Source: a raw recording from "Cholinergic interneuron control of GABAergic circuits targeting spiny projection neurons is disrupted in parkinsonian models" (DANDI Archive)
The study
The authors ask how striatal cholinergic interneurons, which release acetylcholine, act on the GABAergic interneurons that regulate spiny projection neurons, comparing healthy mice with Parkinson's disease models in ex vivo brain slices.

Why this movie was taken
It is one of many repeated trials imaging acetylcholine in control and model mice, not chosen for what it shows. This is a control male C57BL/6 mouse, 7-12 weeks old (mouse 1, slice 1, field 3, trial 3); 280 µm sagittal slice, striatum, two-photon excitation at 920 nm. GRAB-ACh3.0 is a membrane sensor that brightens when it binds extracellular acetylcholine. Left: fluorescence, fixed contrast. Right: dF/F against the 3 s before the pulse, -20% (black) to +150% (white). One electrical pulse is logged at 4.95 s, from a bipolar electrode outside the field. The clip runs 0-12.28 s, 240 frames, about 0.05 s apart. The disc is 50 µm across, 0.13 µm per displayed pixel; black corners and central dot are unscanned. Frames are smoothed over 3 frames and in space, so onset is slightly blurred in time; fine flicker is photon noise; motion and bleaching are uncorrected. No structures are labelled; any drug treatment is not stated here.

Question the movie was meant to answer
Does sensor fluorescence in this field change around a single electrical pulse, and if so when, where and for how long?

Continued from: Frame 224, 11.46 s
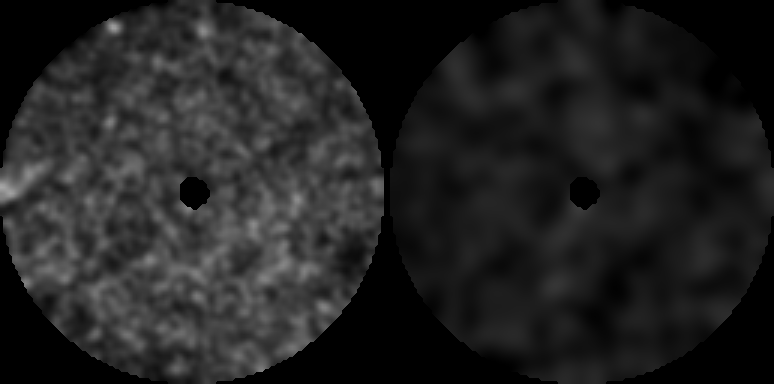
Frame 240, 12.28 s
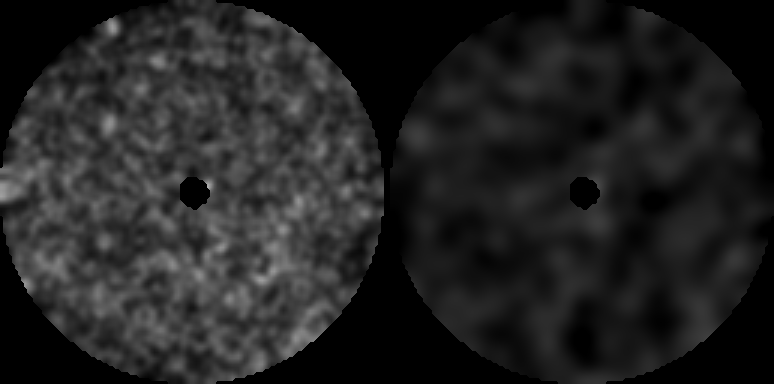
The striatum ends the recording at rest, about 7.3 s after the pulse, with no new acetylcholine release in this interval. GRAB-ACh3.0 stays a few percent below baseline, and that small deficit still neither deepens nor recovers, so slow bleaching remains likelier than a cholinergic pause. A faint patch between the centre and the margin shifts and changes outline from 12.02 to 12.28 s, no larger than the flicker. The coarser contrast of the last frame probably reflects less temporal averaging at the clip's end.

Over the whole trial, the only clear release is one field-wide transient: it begins around the pulse, peaks within about 0.1 s at an average of 85%, and is back near rest in most neuropil by 1.3 to 1.9 s. A small brightening of 4 to 6% from about 6.9 to 8 s is the only later change above noise, and its cause is open. The main transient fits brief, synchronous release from many cholinergic varicosities, followed by diffusion, enzymatic clearance and sensor unbinding. One trial cannot show which step limits the decay, or how the GABAergic interneurons responded.

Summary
Striatal cholinergic interneurons release acetylcholine from many varicosities on branching axons, diffusion and acetylcholinesterase remove it, and GRAB-ACh3.0 brightens while bound. From 0 to 4.83 s the neuropil stayed near baseline, apart from an early bleaching-like sag, with no release event above the noise, although steady tonic release would be invisible in this map. Brightening first appeared at 4.88 s, was clear by 4.93 s and covered the field by 4.98 s. The sensor peaked near 5.04 s at an average of 85% above baseline. The early central excess faded as the margins caught up; other control recordings of this set show the same centre-first start, so it probably reflects scan order rather than a spreading source. Bound sensor then fell to about 30 to 45% in the centre by 5.34 s, slowed between about 5.4 and 5.75 s, regained its earlier pace, and neared rest by 6.2 to 6.8 s. A small brightening of 4 to 6% came and went between about 6.9 and 8.2 s; otherwise no second release followed up to 12.28 s. This fits one synchronous release, then clearance and sensor unbinding. The sensor recovers two to three times faster in control recordings from other mice, so its unbinding alone probably does not set the pace here.

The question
Yes: one transient accompanies the pulse, and the movie answers clearly for this trial. Fluorescence rises between 4.88 and 4.98 s, peaks near 5.04 s, falls to half its peak by about 5.35 s, and is near rest 1.3 to 1.9 s after the pulse. It involves nearly the whole neuropil, except the bright edge structure and the dim patch, which respond weakly. The frames at 4.93, 5.34 and 6.22 s show the rise, decay and recovery against rest at 0.00 s. Onset is answered only partly: the apparent lead of about 0.07 s probably comes from smoothing. One trial without a blocker cannot prove that the pulse caused the release.

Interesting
1. Lower neuropil declined more slowly. It peaked no higher than the upper neuropil (87 against 90%) but took about 0.48 s to halve, against 0.29 s. Clearance may be slower or release more prolonged there, though movement could contribute; a larger initial response is not the explanation. A neighbouring field of the same slice shows the same tendency, while two other mice do not. I am fairly sure of the difference, unsure of its cause. Averaging repeated trials, then adding an acetylcholinesterase inhibitor, which lengthens this signal in other striatal slices (PMC13449880), would test this.

2. The decay slowed between about 5.4 and 5.75 s, then sped up again, and a patch around a bright punctum in the upper neuropil stayed 15 to 20% above its surroundings until about 6.25 s. Lingering acetylcholine, a little extra release or a slight focus shift could explain both; a single slow unbinding phase would not speed up again. Confidence in the pattern is moderate, in any cause low. Averaged traces, a structural reference channel to detect focus shifts, and brief acetylcholine puffs to measure sensor kinetics would help separate these.

3. A small brightening of 4 to 6%, strongest in the lower neuropil, appeared from about 6.9 to 8 s, and no clear dip below baseline followed the transient. Resumed, unsynchronised firing could cause the first, but so could focus drift. For the second, either the interneurons did not pause, or tonic acetylcholine was too low, or the dip too small, to detect; slow bleaching could mask or mimic it. Confidence is low. Cell-attached recording from interneurons during imaging, plus a muscarinic antagonist to measure tonic sensor occupancy, would test this.

